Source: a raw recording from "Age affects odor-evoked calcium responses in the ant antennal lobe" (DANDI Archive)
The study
The authors image odour-evoked calcium signals in the antennal lobe of living clonal raider ants (Ooceraea biroi), asking whether odour coding differs between young, nurse-like ants (about two weeks old) and older, forager-like ants (about two months old). Ants receive five general odorants or two alarm pheromones, at 3% or 48% in paraffin oil, or the solvent.

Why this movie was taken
It is one trial of many in that collection, not selected for what it shows. An 18-day-old worker receives 48% ethanol, a general odorant, triggered from 2.4 to 7.4 s. GCaMP6s in Orco-positive olfactory sensory neurons reports calcium in their axons in the glomeruli. Right lobe; up is lateral, right is anterior. Two-photon; 40 volumes, 1.21 s apart, 0 to 47.18 s; 0.385 µm per pixel. Top: mean of 4 planes 25-70 µm deep; bottom: 4 planes 85-130 µm deep; glomeruli outside these planes are missed. Left: fluorescence, contrast set separately for each row. Right: dF/F against the first 3 volumes (dark grey none, brighter a rise, black a fall). Planes were aligned in x and y only, so depth shifts can cause flicker or mottling; bleaching is uncorrected.

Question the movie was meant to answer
Does calcium in the imaged glomeruli change around the ethanol stimulus and, if so, where, when and for how long?

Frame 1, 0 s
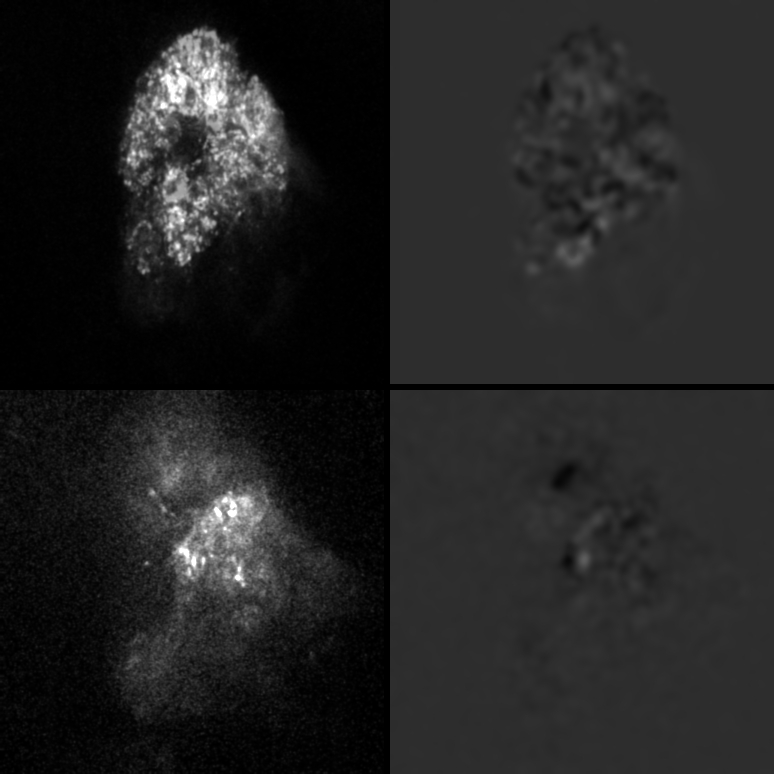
The antennal lobe is resting before ethanol arrives, and its sensory axons hold only baseline calcium. Orco-positive olfactory sensory neurons run from the antenna into this lobe. In ants and other insects, neurons expressing the same odorant receptor generally converge on the same glomerulus, and the clonal raider ant has roughly 500 glomeruli. When an odorant opens receptor-Orco channels, spikes travel to the axon terminals and calcium enters, driving transmitter release onto projection neurons and local interneurons. GCaMP6s therefore reports the lobe's input, filtered by the sensor's slow decay.

Resting GCaMP6s fluorescence fills the shallower lobe with tightly packed, granular axon terminals around a dim core, probably neuropil or tracts with few labelled axons. Deeper down, a central cluster of bright terminals stands out from faint, hazy tissue, so weak responses there would be harder to detect. Brightness here reflects sensor amount and axon density as well as calcium.

The dF/F map shows small rises beside small falls, including a slightly raised patch at the medial end of the shallow lobe. This volume is part of its own baseline, so the mottling most likely reflects slight movement and noise. Ethanol will test whether a few glomeruli, many or none are recruited.

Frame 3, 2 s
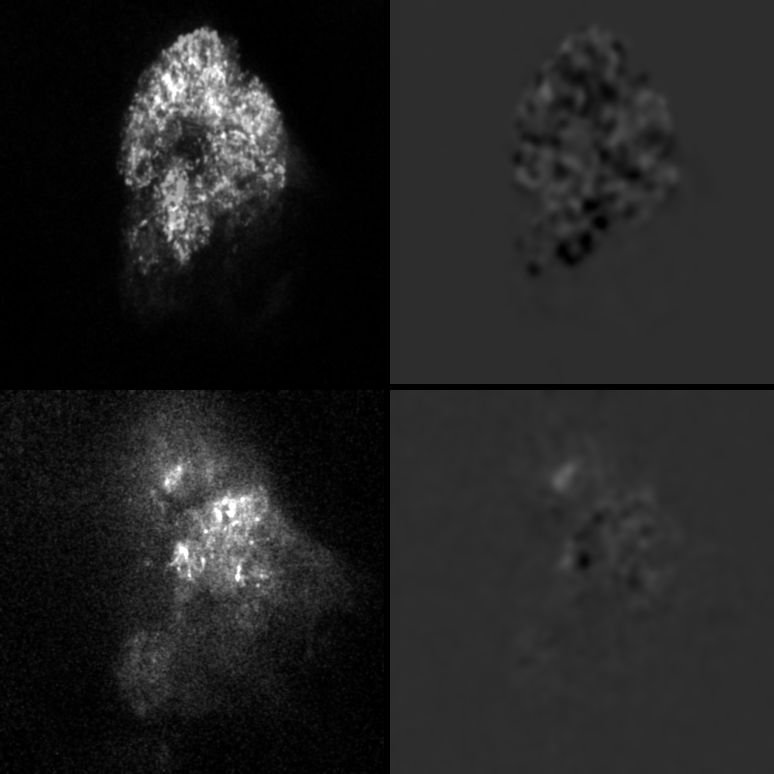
The sensory axons show no recognisable ethanol response yet. This volume falls at the odour trigger, and ethanol probably still has to travel down the line and reach the receptors before calcium can rise in the terminals. The shallow lobe has lost signal in a row of spots at its medial edge, while granular terminals elsewhere have rearranged, with rises and falls intermixed. Ethanol would be expected to raise calcium across whole glomeruli, so a small depth shift of the brain, perhaps from the ant's own movement, explains this better.

Deeper, a small lateral cluster of terminals brightens in the fluorescence itself. That could be a spontaneous calcium rise, but the rounded posterior-medial neuropil also comes into clearer outline, which favours tissue moving into the imaged planes. The same places deviated oppositely at 0 s, as expected when both volumes contribute to the baseline. Real recruitment should outlast this flicker and fill glomerulus-sized patches.

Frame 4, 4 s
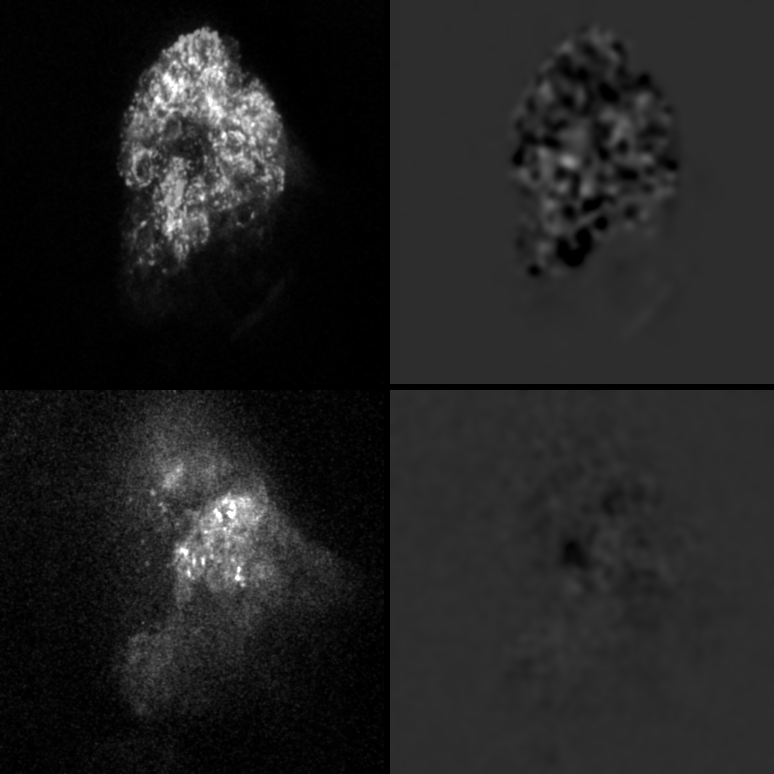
The antennal lobe still shows no clear ethanol response about a second after the trigger; what stands out is the tissue shifting in depth. In the shallow lobe, rounded glomerular outlines now emerge, several as bright rims around dim centres, near the posterior edge, beside the core and anteriorly. In other Hymenoptera, sensory axons end mainly in a glomerulus's outer shell, so rims like these probably mark sections through glomerular middles. The medial loss has deepened, and a faint thin strand has appeared outside the lobe, as expected if different tissue has entered the planes.

Small rises next to the core could hide early calcium entry, but they sit among equally strong falls and do not clearly fill a glomerulus. The deep lateral cluster returned to near baseline within one volume, fast for GCaMP6s decay, which further favours movement over a spontaneous calcium rise. The central deep terminals show mainly a local loss at their posterior edge.

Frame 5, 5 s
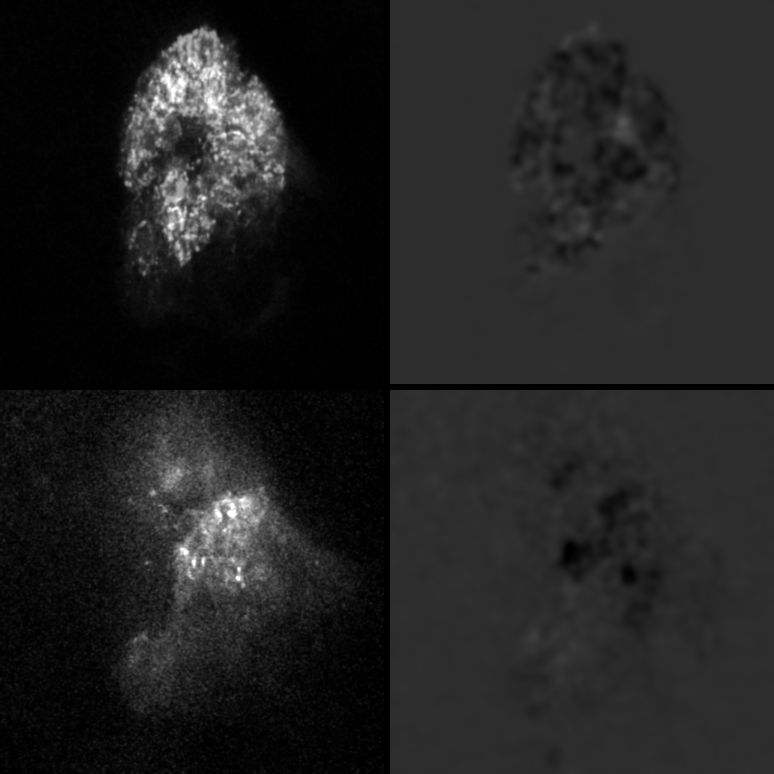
The shallow lobe has mostly settled back toward its baseline depth, and any ethanol response about 2.5 s after the trigger is at most weak and local. The strong mottling has faded, the medial loss has largely recovered and the strand outside the lobe has dimmed. The rise beside the core has vanished within one volume, so it was probably movement rather than calcium entry.

Two rises now stand out: a small patch anterior to the core, already raised at 4 s, and a new rounded one in the medial lobe that looks about the size of a glomerulus. Calcium entering the terminals of one receptor type could produce such patches, but they are faint and border equally strong falls, so they remain candidates until they persist.

In the deep lobe, losses have grown along the posterior and anteromedial edges of the central terminals. Reduced spontaneous firing or presynaptic inhibition could lower calcium there, but residual depth shift, perhaps with some bleaching, explains such edge-bound spots better.

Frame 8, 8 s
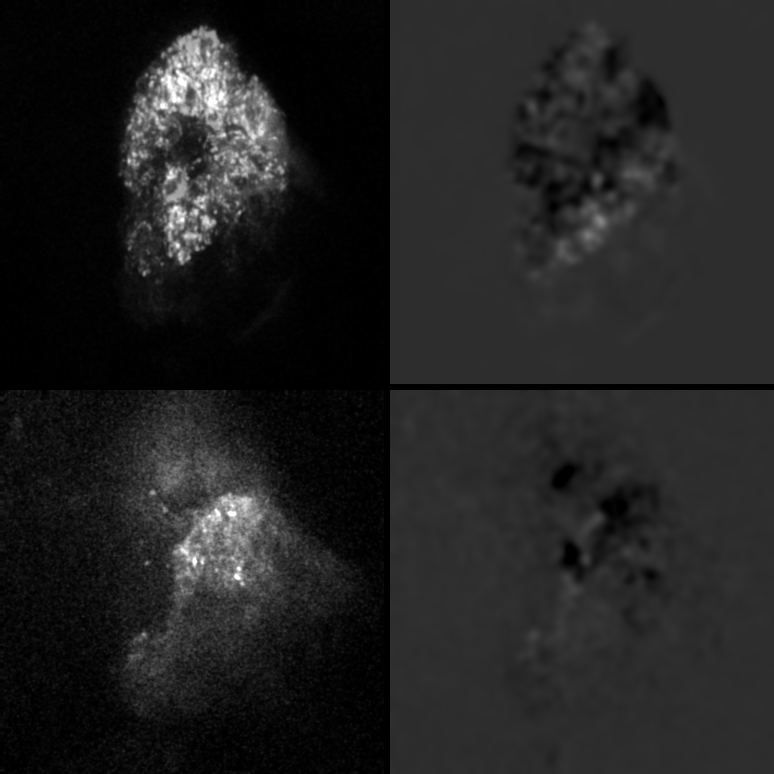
The antennal lobe shifts abruptly just after the odour trigger ends, and no ethanol response can be separated from that movement. Both candidate patches in the shallow lobe had persisted: the one anterior to the core stayed raised through 7 s, and the rounded medial one strengthened at 6 s and weakened at 7 s. Compared with pre-odour volumes at the most similar placement, however, each is within about 11% of its starting brightness, hardly beyond their scatter before ethanol arrived. They are therefore weak evidence for calcium entering the terminals of one or two receptor types.

By 8 s the anterior patch is lost among falls, and a string of bright spots lines the anteromedial edge, where terminals had read as losses at 7 s. The fine pattern of terminals now closely matches that at 0 s, so the brain has mostly returned to its first placement, yet this edge is about a quarter brighter than it was then. Calcium entry there is possible, but the same edge differed by as much between volumes before the odour. Falls spread posteriorly and at the anterolateral edge, and in the deep lobe the small lateral cluster fades and losses deepen around the central terminals. A tilt of the tissue, perhaps from the ant's own muscles, explains this combination better than an odour-off response.

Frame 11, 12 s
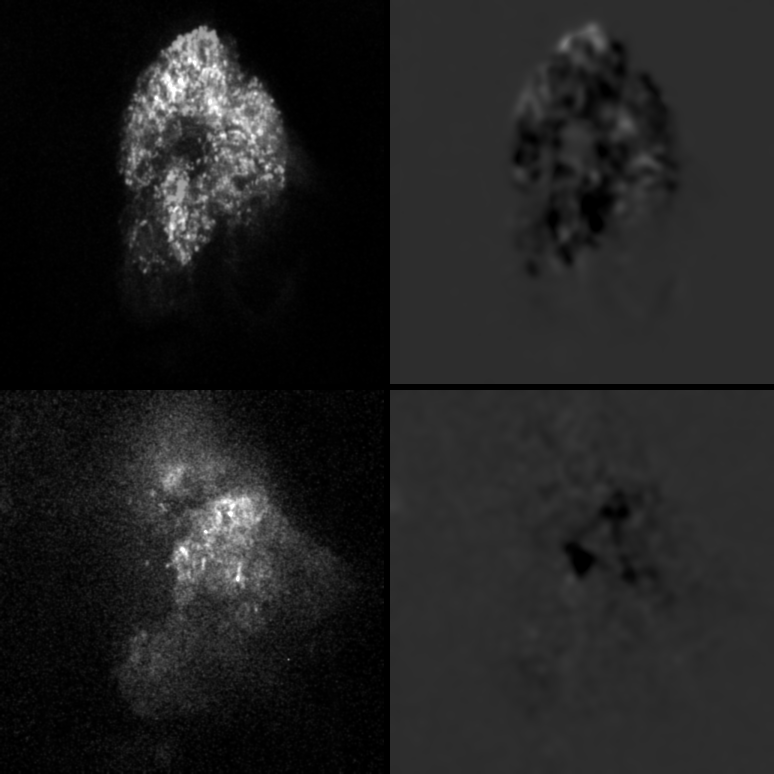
The tissue shifts again about 5 s after odour offset, and no clear glomerular response to ethanol emerges. The row of raised terminals along the shallow lobe's anteromedial edge lasted through 11 s, but by 12 s much of that row reads as a deep loss, too abrupt for GCaMP6s simply to decay. Persistence over a few volumes does not by itself establish calcium entry.

Other parts of the lobe change with it: the lateral tip rises, the strand outside the lobe fades, and the deep lateral cluster recovers its brightness, much as at 2 s. The patch anterior to the core, lost at 8-10 s, also reappears at 11-12 s at nearly its former strength, without a new stimulus. That suggests it follows the tissue's placement. Deep terminals look stretched along the mediolateral axis, suggesting the brain moved during the scan.

A faint rise near the anterior edge persists from 8 s, roughly a tenth above its pre-odour brightness relative to the rest of the lobe, but breaks into arcs. Weak calcium entry there remains possible. The lasting loss at the posterior edge of the deep terminals more likely reflects displacement or bleaching than inhibition.

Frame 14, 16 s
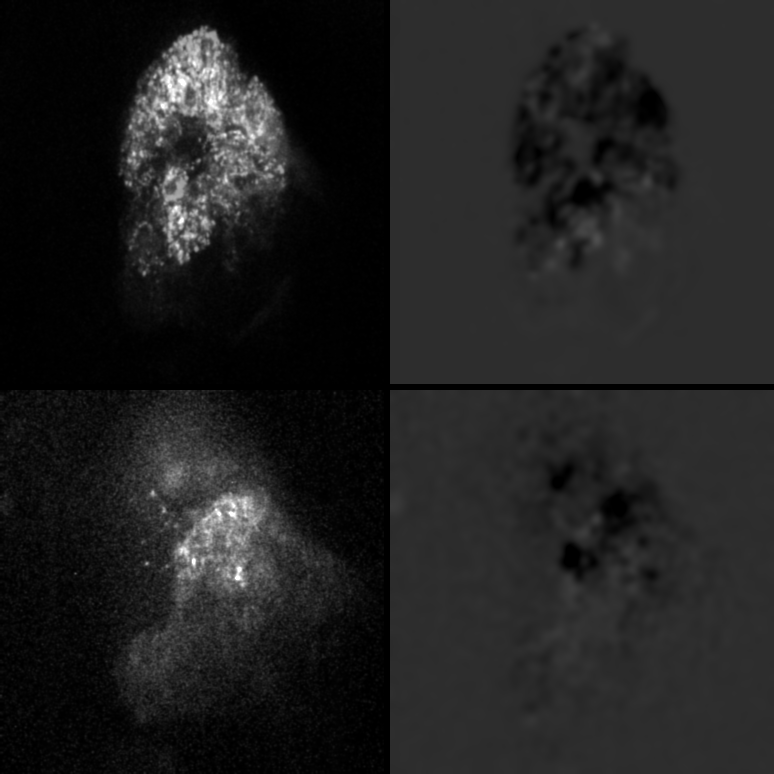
The antennal lobe still shows no lasting response to ethanol. Nearly 9 s after odour offset, the brain has moved back toward the placement it held at 0-1 s and again at 8-10 s, far from its 4 s position. As in those earlier volumes, the glomerulus just medial to the core shows a bright rim around a dim centre. The strand outside the lobe brightens from 13 s and is fading again by 16 s. A pattern of terminals that recurs without odour suggests repeated movement, perhaps driven by the ant's muscles, rather than calcium.

The arc-like anterior rises last through 15 s, then largely vanish in one volume as a strong loss opens at the anterolateral edge. That joint change weakens the case for calcium entry there. New medial rises, building from 13 s, lie beside a deep loss and begin too late for a simple odour response.

The deep lateral cluster fades over 15-16 s and now reads as a loss, while losses around the central terminals widen. Displacement, with some bleaching, explains this more readily than inhibition.

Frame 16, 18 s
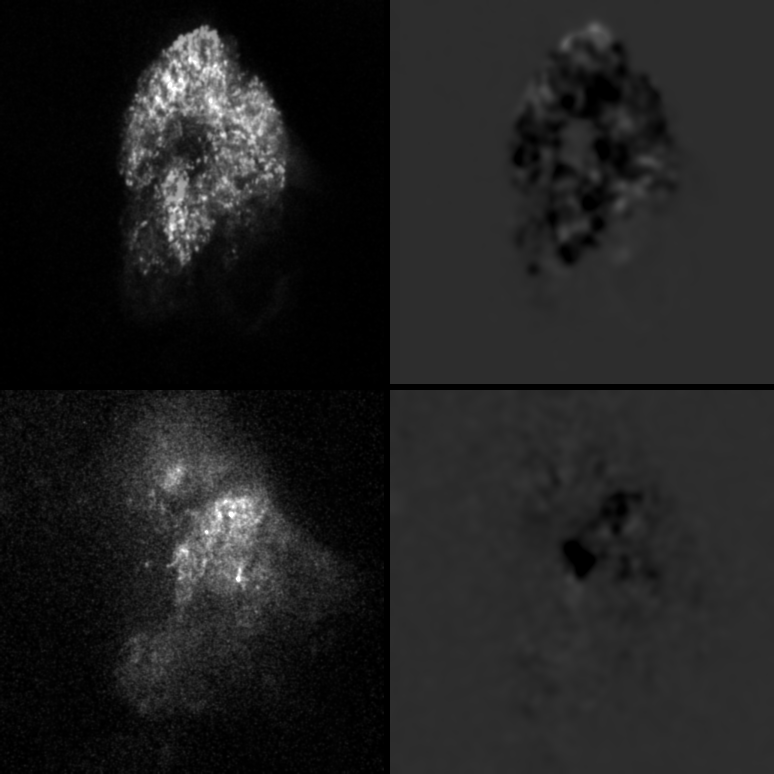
The brain appears to be swinging back toward its 12 s position, about 10 s after odour offset, and no ethanol response emerges. As then, the lateral tip rises, losses line the medial lobe, the deep lateral cluster regains brightness and the deep terminals look stretched mediolaterally. The bright-rimmed glomerulus medial to the core fills in by 18 s, probably because the planes now cut more of its axon-rich shell. Its dim centre need not have gained calcium.

The medial rises move to the medial tip at 17 s and turn into losses at 18 s, which fits moving terminals better than GCaMP6s decay. Rises on the anterior side strengthen at 17 s and partly persist as streaks, but they are late and do not fill a clear glomerulus.

The posterior loss in the deep terminals consolidates even as the lateral cluster recovers. Slow drift or local bleaching probably adds to the reversible movement there; sustained presynaptic inhibition is possible but unsupported.

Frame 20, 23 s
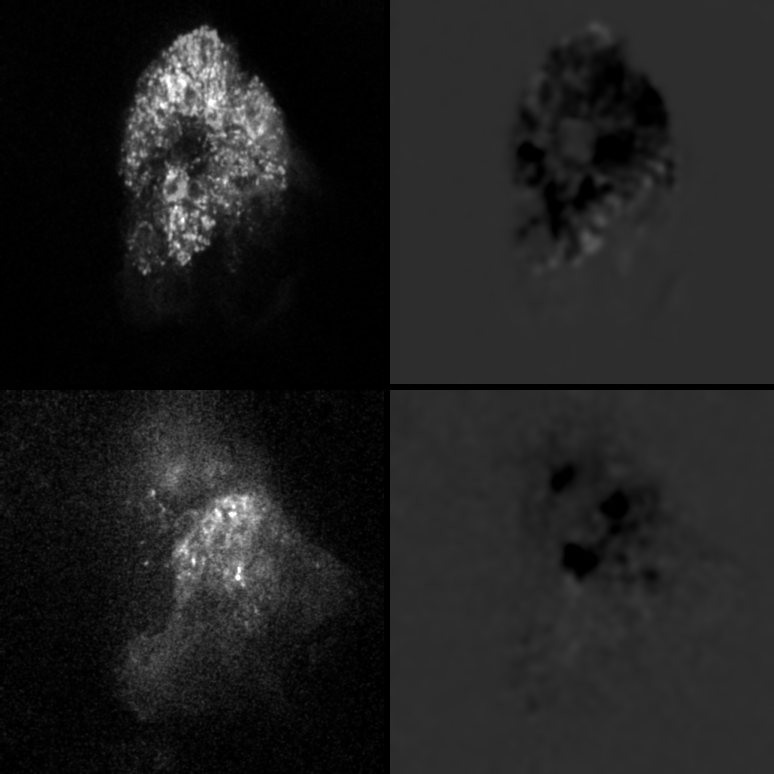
The brain holds one position from about 18 to 22 s, then jumps within one volume toward its 16 s position; no ethanol response emerges. During the hold, terminals keep nearly the same pattern of rises and losses, including the anterior streaks, so this movement comes in steps with pauses. A still brain can therefore show steady "rises" without calcium entry.

At 23 s, the glomerulus medial to the core again shows a bright rim and dim centre, another outline sharpens near the posteromedial edge, and the deep lateral cluster fades into a loss. Anterolateral losses spread while a row of terminals rises along the anteromedial edge. Such opposite, simultaneous changes in both depths fit displacement better than late odour signalling.

The outside strand is visible at 21-22 s, before the jump, so it does not mark a single placement. The deep posterior loss survives both positions, which favours drift or bleaching there.

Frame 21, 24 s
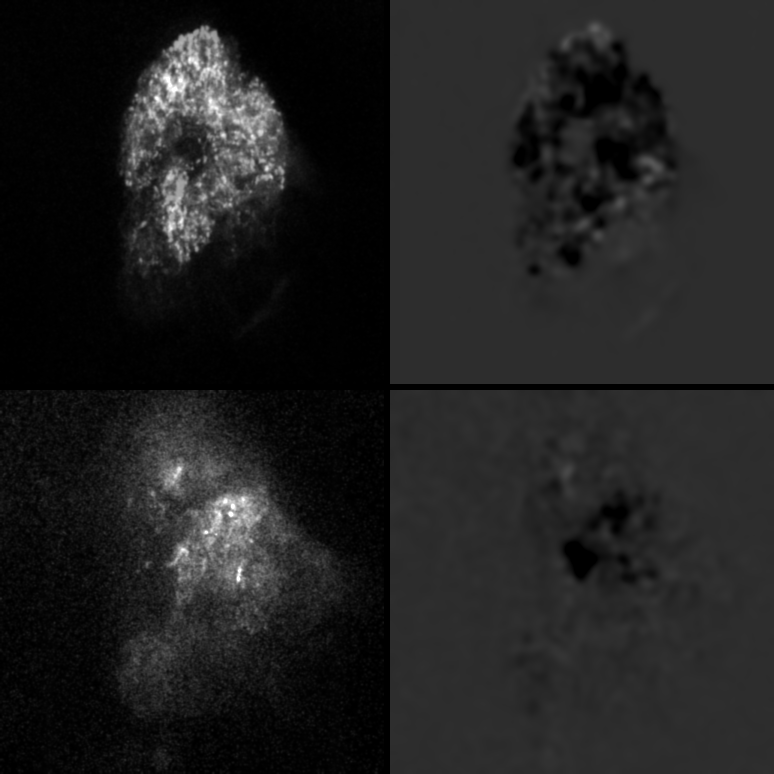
The brain springs back within one volume toward the position it held from 18 to 22 s, so its excursion at 23 s was brief; about 17 s after odour offset, no ethanol response emerges. In the shallow lobe, the glomerulus medial to the core again fills in, and the raised terminals along the anteromedial edge break up, with a compact loss opening beside them at the medial end. The strand outside the lobe sharpens.

The deep lateral cluster turns from a clear loss to a faint rise as its terminals brighten into a short streak. GCaMP6s can rise this fast, but other deep terminals stretch along a similar axis and the posteromedial neuropil loses its crisp outline, so returning tissue, moving during the scan, is likelier than a calcium burst.

An arc of terminals rises at the anterior edge, but it is late and surrounded by losses. The deep posterior loss persists through this reversal too, consistent with drift or bleaching.

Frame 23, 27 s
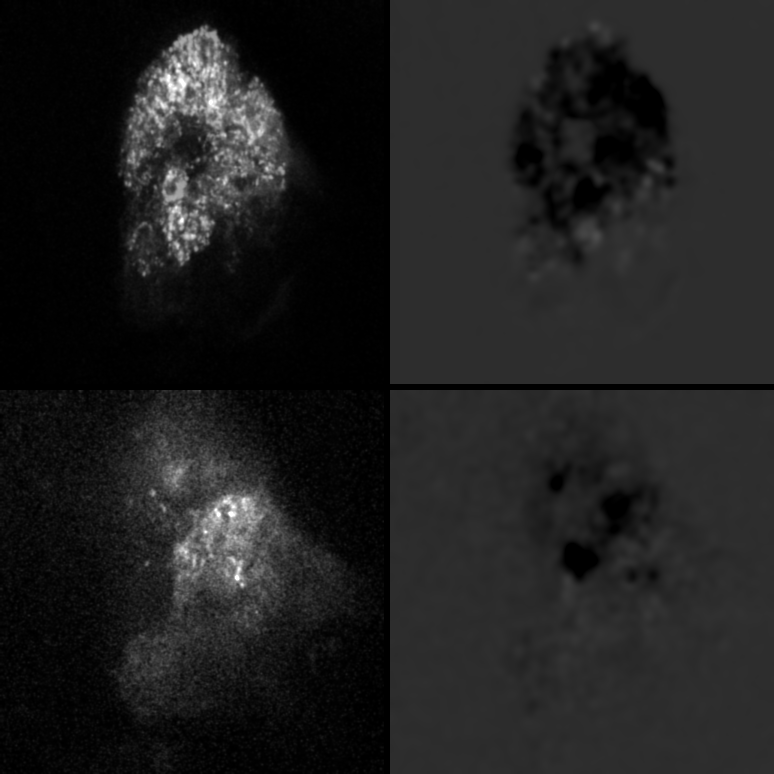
The brain holds its position for one more volume, then jumps again by 27 s to the placement seen at 16 and 23 s; nearly 20 s after odour offset, no ethanol response emerges. At 25 s the medial loss widens and the anterior arc stays raised, so neighbouring volumes still differ within a hold. By 27 s, the glomerulus medial to the core again shows a bright rim around a dim centre, the posteromedial glomerulus regains its ring-like outline, and the deep lateral cluster falls from a slight rise to a loss.

A rounded patch in the medial lobe now rises where terminals read as a deep loss at 25 s. It could pass for calcium entering one glomerulus, but its arrival with the jump makes displaced terminals likelier.

Losses now cover more of the lateral and anterolateral shallow lobe, and the deep posterior loss persists; displacement with gradual bleaching probably explains both better than broad presynaptic inhibition.

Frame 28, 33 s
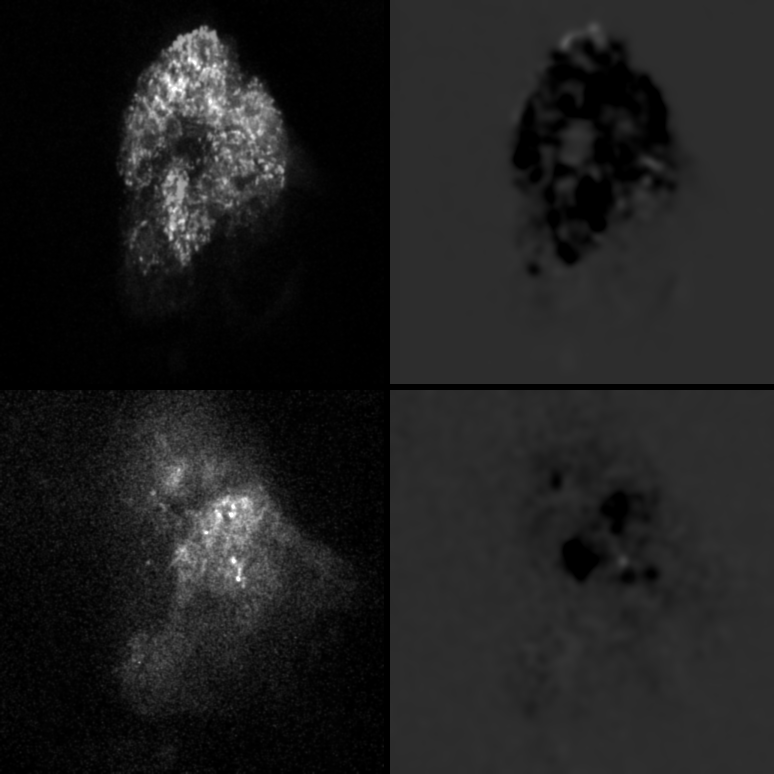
The brain keeps swinging between its two main placements, and about 25 s after odour offset no ethanol response has emerged. At 28-29 s the glomerulus medial to the core fills in, the lateral tip rises and the deep lateral cluster brightens; at 30 s the rim, dim centre and deep loss all return. The rounded medial rise at 27 s vanishes by 28 s, and only small rises reappear near it at 30 s, so it follows tissue position rather than lasting calcium entry.

By 33 s the shallow lobe again resembles the 18-22 s hold, with a raised lateral tip and deep medial losses, yet the deep lateral cluster has only partly recovered. My two-position picture was therefore too simple: the tissue probably also tilts or stops partway.

Losses now cover most of the axon-rich shallow lobe in both placements, and the deep posterior loss never reverses. Gradual bleaching plus drift probably underlies this, though a fall in resting calcium cannot be excluded.

